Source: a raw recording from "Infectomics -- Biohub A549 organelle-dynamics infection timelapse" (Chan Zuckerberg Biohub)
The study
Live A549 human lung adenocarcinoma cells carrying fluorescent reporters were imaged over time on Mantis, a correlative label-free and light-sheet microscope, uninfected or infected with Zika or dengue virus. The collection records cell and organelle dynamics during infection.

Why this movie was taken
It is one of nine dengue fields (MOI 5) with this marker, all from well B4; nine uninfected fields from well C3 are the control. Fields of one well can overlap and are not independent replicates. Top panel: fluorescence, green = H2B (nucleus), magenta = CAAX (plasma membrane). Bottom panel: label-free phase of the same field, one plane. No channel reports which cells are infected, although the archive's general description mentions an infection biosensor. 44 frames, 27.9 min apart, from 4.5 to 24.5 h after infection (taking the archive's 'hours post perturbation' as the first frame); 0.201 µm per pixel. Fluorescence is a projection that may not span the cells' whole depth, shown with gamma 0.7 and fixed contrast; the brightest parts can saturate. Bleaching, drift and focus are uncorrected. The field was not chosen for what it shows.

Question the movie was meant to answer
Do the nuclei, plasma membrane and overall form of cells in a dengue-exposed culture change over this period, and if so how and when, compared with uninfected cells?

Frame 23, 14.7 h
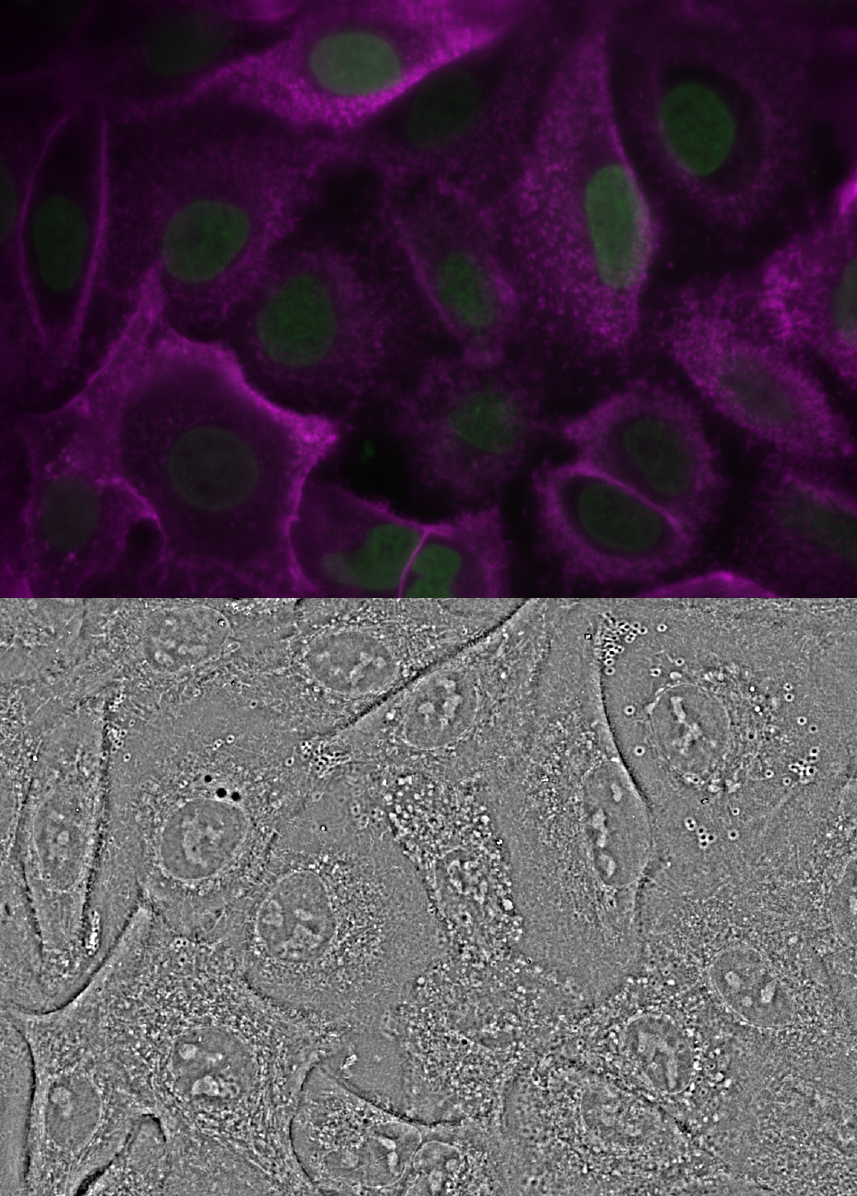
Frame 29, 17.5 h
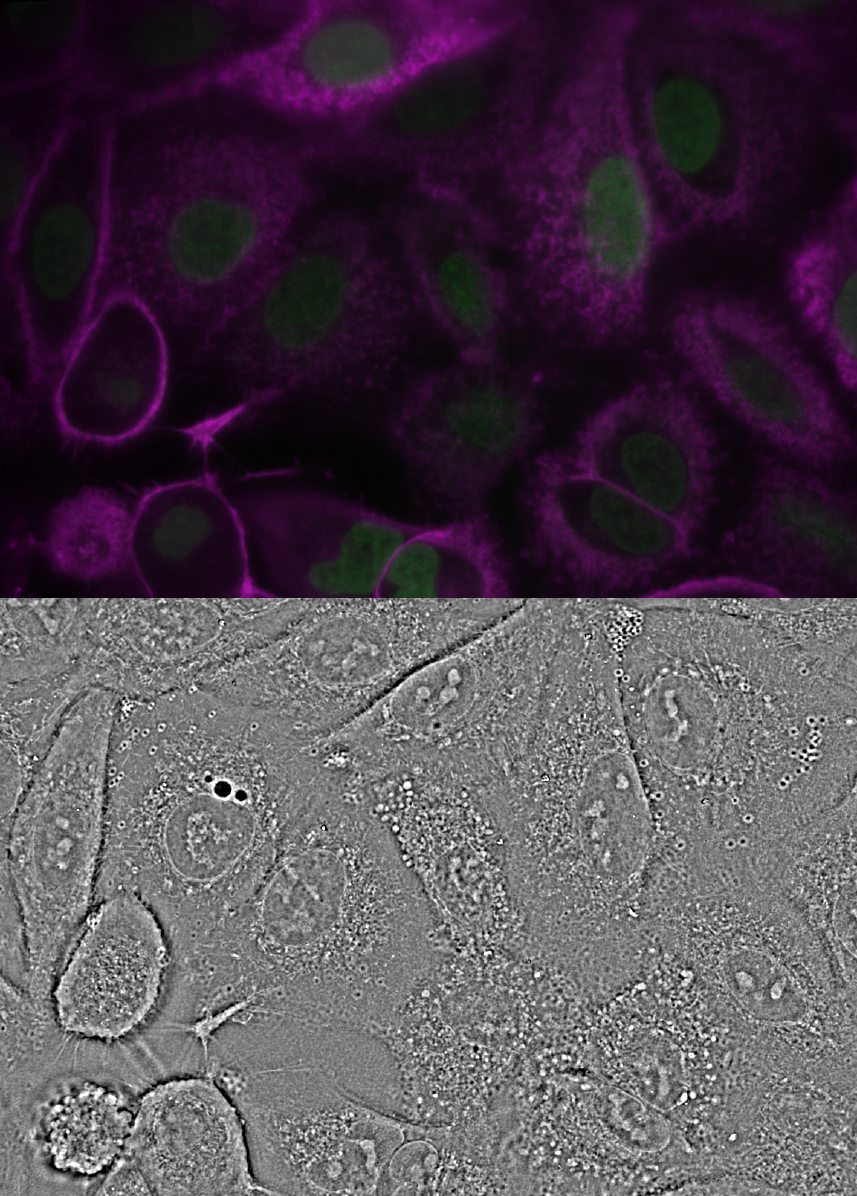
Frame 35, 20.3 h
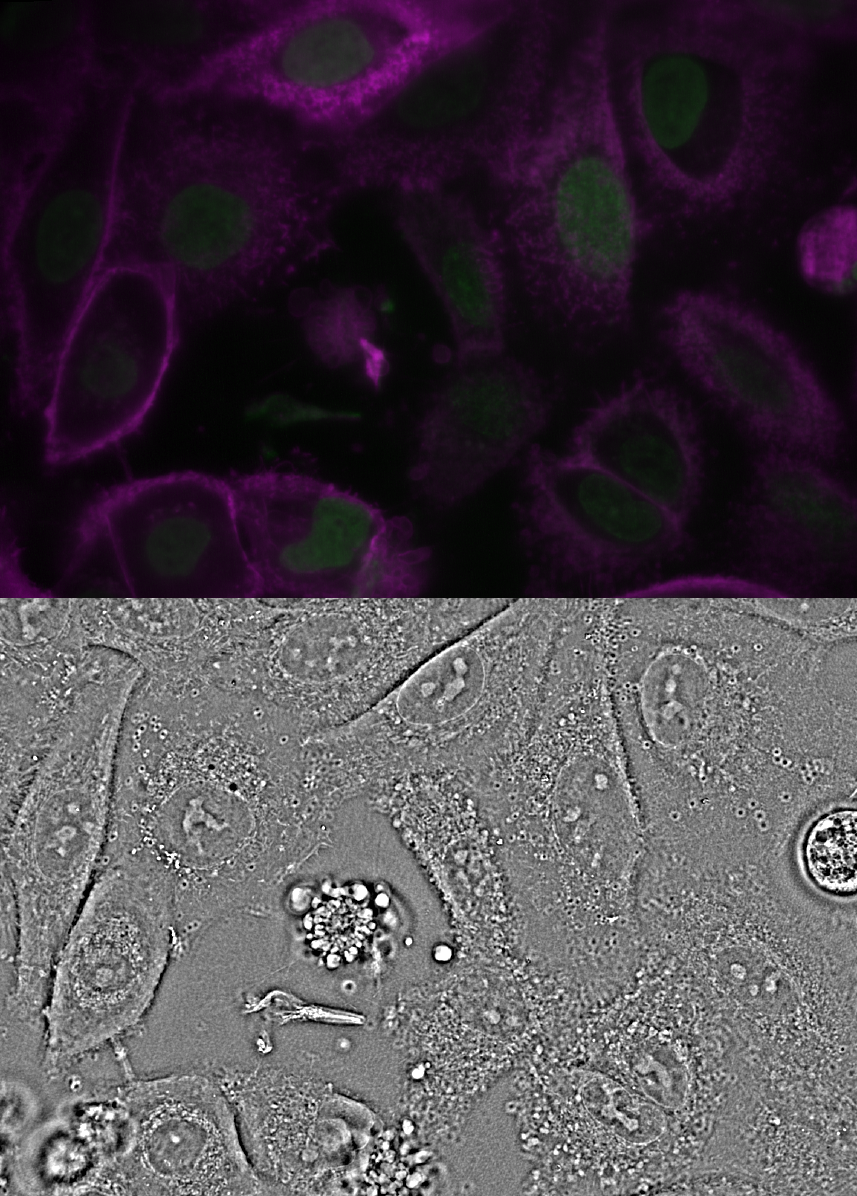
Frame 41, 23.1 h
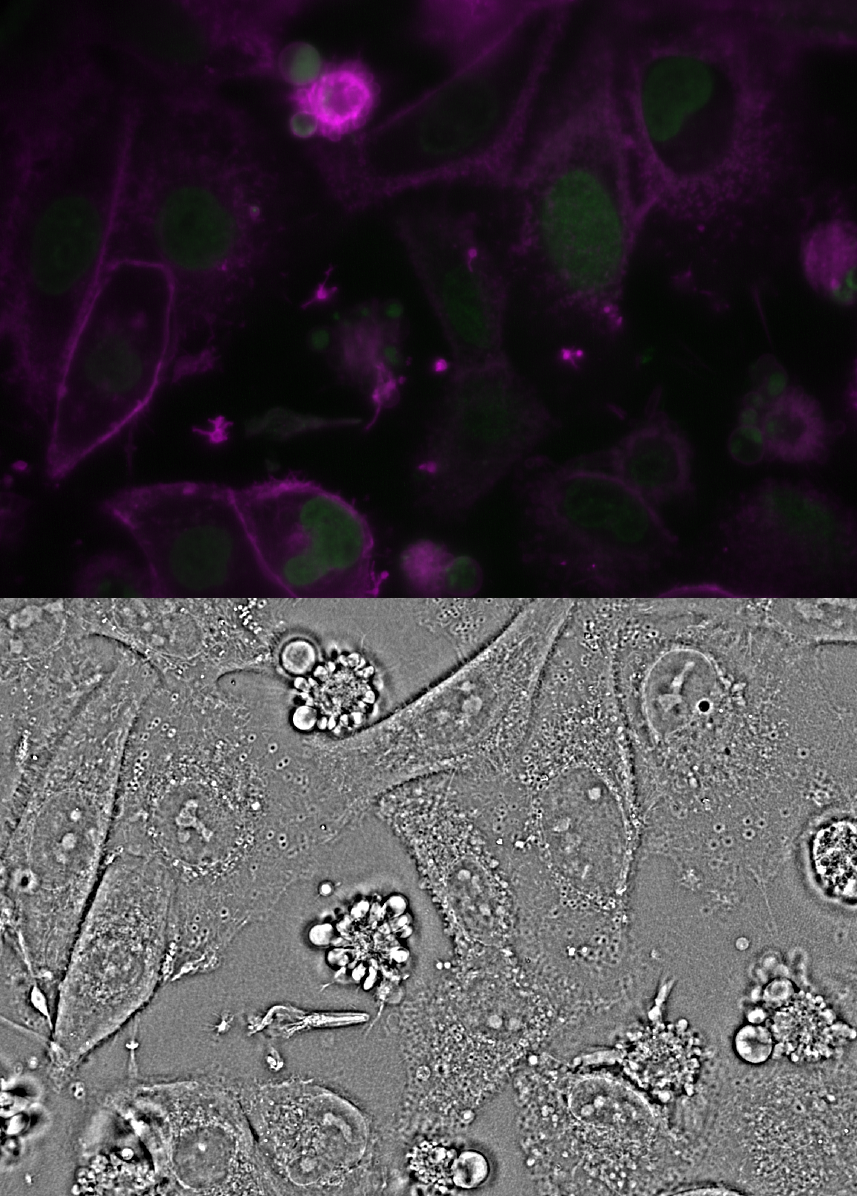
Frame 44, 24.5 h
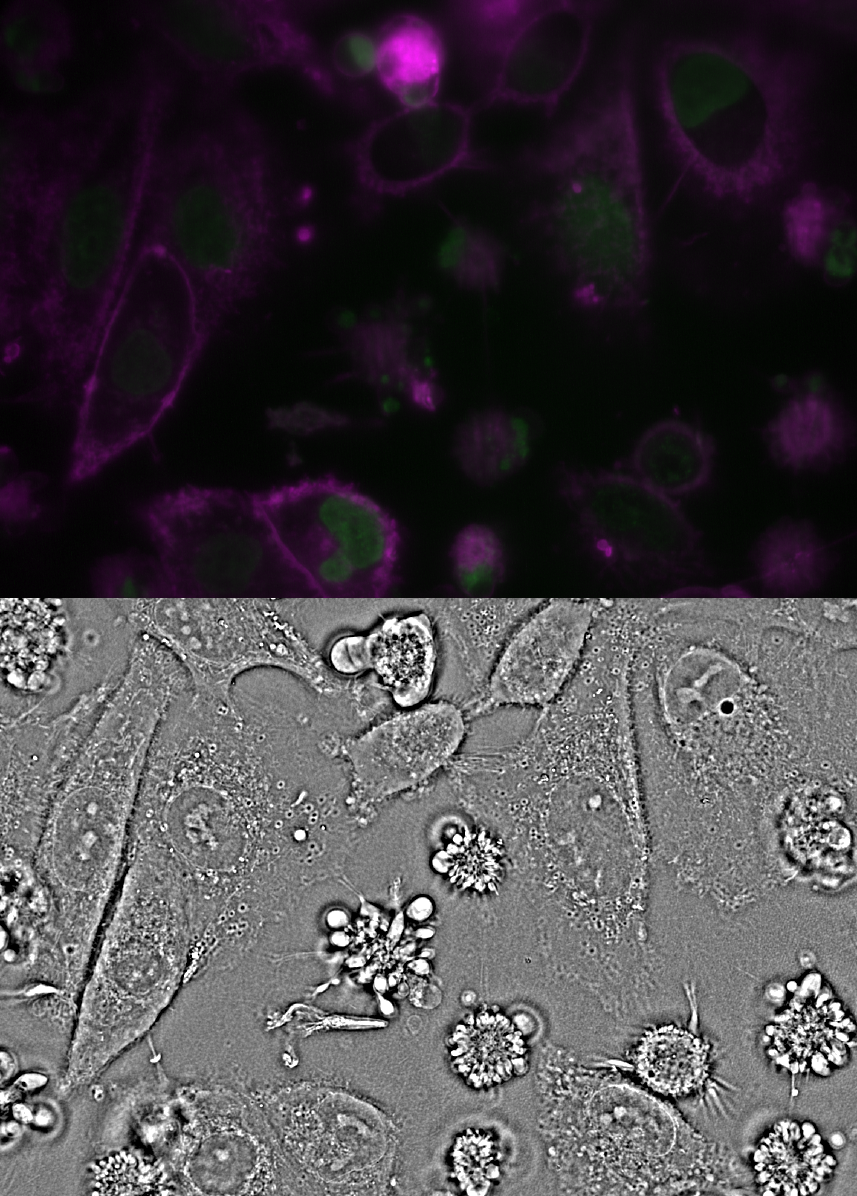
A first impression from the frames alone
Flat cells collapse abruptly and faster with time, earlier than the dengue death time cited in the notes. Seen: the first flat cell becomes a blebbed ball by 17.1 h, three more follow by 19.8 h and one by 20.8 h. From 22.6 to 24.0 h about as many collapse again or more, including three within the single 23.6 h interval. Each full collapse takes one or two intervals, with no gradual shrinkage visible beforehand. The earlier comparison found no such wave in three uninfected fields and the same kind of loss in two other dengue-well fields. Inference: a near-synchronous infection at high MOI reaching a commitment point would give this accelerating curve, but signals from dying neighbours, or a toxic factor in the inoculum or the well, could do so too. Death prominent around 48 h in another A549 study makes a 17 h onset worth explaining.

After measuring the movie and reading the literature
Dengue-exposed lung cells die within one day
In one well of lung cells given dengue virus, flat cells in 3 of 3 fields abruptly shrivelled into blebbing balls from about 13 to 18 hours onward, with no clear case in 3 fields of one untreated well, but neither a speeding-up nor the virus as cause was shown.

First, what this movie cannot show. Nothing marks infected cells, the control is an untreated well rather than a mock-inoculated one, and each condition is one well. The virus as cause is therefore an inference. The claimed acceleration was testable and was not supported: p = 0.12 in this field (0.08 to 0.22 with edge or sister events handled differently) and p = 0.60, with the opposite sign, in a second dengue field. With 7-11 events a real acceleration could be missed.

What is seen is abrupt cell death. Flat A549 cells collapse singly into balls of blebs and leave bare substrate: 11 collapses by eye from 17.1 to 24.0 h in this field, 7 from 13.3 h in a second, and at least 5 from about 17.5 h in a third. H2B breaks into pieces in several, so the form is apoptotic-like; no caspase was measured. Three uninfected fields show no clear case, although I viewed 25, 25 and 9 of their 44 frames and two small edge objects are ambiguous. Area of strong phase contrast separates all three dengue fields from all three controls at each of three thresholds. Counts of such objects do not at the lower thresholds, and plain texture rises in one control too.

Two of the three collapses at 23.6 h are sisters born at about 7.3 h, so the late burst contains fewer independent events. Similar death times of sisters are known under cisplatin. This is one pair, and the contrasting neighbours have unknown ancestry.

The onset does not contradict print. The nearest paper I opened, PMC7766445, reports 7-15 % dead A549 cells at 24 h at MOI 2; the 48 h figure is when bulk death becomes prominent. What is left as new is the timing of individual collapses in this well.

Could the processing produce it? The fluorescence projection may miss part of rounded, raised cells, gamma and fixed contrast alter brightness, and one phase plane loses focus on tall balls. These affect brightness and edge counts, but the shape change is seen in both channels and lasts hours. Field edges hide some events, and detached cells could leave. All 44 frames were supplied, and no averaging in time was stated.

Virus-induced apoptosis is my best explanation, about 60 %; a toxic inoculum or bad well about 28 %. Light alone is unlikely, but bleaching was not perfectly matched: magenta fell 80 % here against 40-58 % in controls. Replicate wells, inactivated inoculum, caspase inhibition and viral antigen staining would decide.

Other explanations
1. Toxic component of the inoculum or an unhealthy well: about 28 %. For: no vehicle or inactivated control, one well each. Against: cells still divide at 7 h and no collapse was noticed before 13 h in the dengue fields; weak, because a slow toxicity would look the same.
2. Phototoxicity alone: about 7 %. Against: the listed timing is the same and controls lack clear collapses. But the match is imperfect (frames 1 to 43): mean green fell 76 % in main and 65-69 % in the two brighter controls, 42 % in the dim one; mean magenta fell 80 % in main against 40-58 %. Loss of cells itself lowers these means. Light added to infection stress is not excluded.
3. Signals from dying neighbours, as a contributor: about 10 %, overlapping the others. For: adjacent deaths one frame apart in other5 (20/21) and other3 (29/30, 34/35). Against: in the main field one touching cell collapsed at frame 40 while its neighbour was still spread at 44. No clustering test was run.
4. A near-synchronous commitment point with an accelerating curve: about 10 %, a form of the viral explanation. Against: 0 of 2 fields significant. Few events mean real acceleration could be missed.
5. Detection artefact: under 2 %. Collapses are seen in phase and fluorescence, remain for hours, and differ from mitoses, which are smooth, give lower SD in the one measured, and respread.

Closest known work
NEAREST: PMC7766445 (opened in part): A549, DENV2, MOI 2. Cleaved caspase-3 at 48 h; dead (PI-positive) cells 14.8 % at 24 h (6.8 % in a knockdown-control line), 39 % at 48 h, 66 % at 72 h. Same cell line and virus species (serotype here unknown). Bulk endpoints, not live timing. Left as new: only the time of individual collapses in this one well.
PMC3817122 (opened in part): A549, MOI 0.5 and 5; virus-induced death 'prominent' at 48 h. Probably the first reader's comparison; it describes bulk prominence, not first events.
PMC2045667 (opened in part): A549, MOI 10, stress marker peaking at 48 h; no single-cell death times in the passages read.
PMC9640912 (opened in part): live DENV reporter over 20 h; no death timing in the passages read.
PMC7349056 (opened in part): Zika, A549, low MOI; wild type kept confluency for six days. Runs against quick flavivirus killing of A549, but virus and dose differ.
PMC9510660 (opened in part): dengue, caspase-3 by flow at 24 and 36 h; bulk.
PMC6299096 (opened in part): sister death times correlate (rho about 0.64, 93 pairs) under cisplatin, not explained by proximity. PMC6039982 (opened in part): A549 sisters tend to share death mode under a toxin. The sister pair is a single example of this known kind.
PMC8310316 (search entry only): live single-cell cytopathic effect.

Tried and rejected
Saturation-based detector: missed visible balls. Plain texture fraction: rises in a control above one dengue field. Object counts at the lower thresholds: do not separate the wells; area does. Acceleration: not significant in either field tested. Ancestry of adjacent deaths elsewhere: other5 20/21 and other3 34/35 were already separate when first seen, and other3 29/30 could not be resolved. Spatial clustering, survival curves and other3's trend: not run.

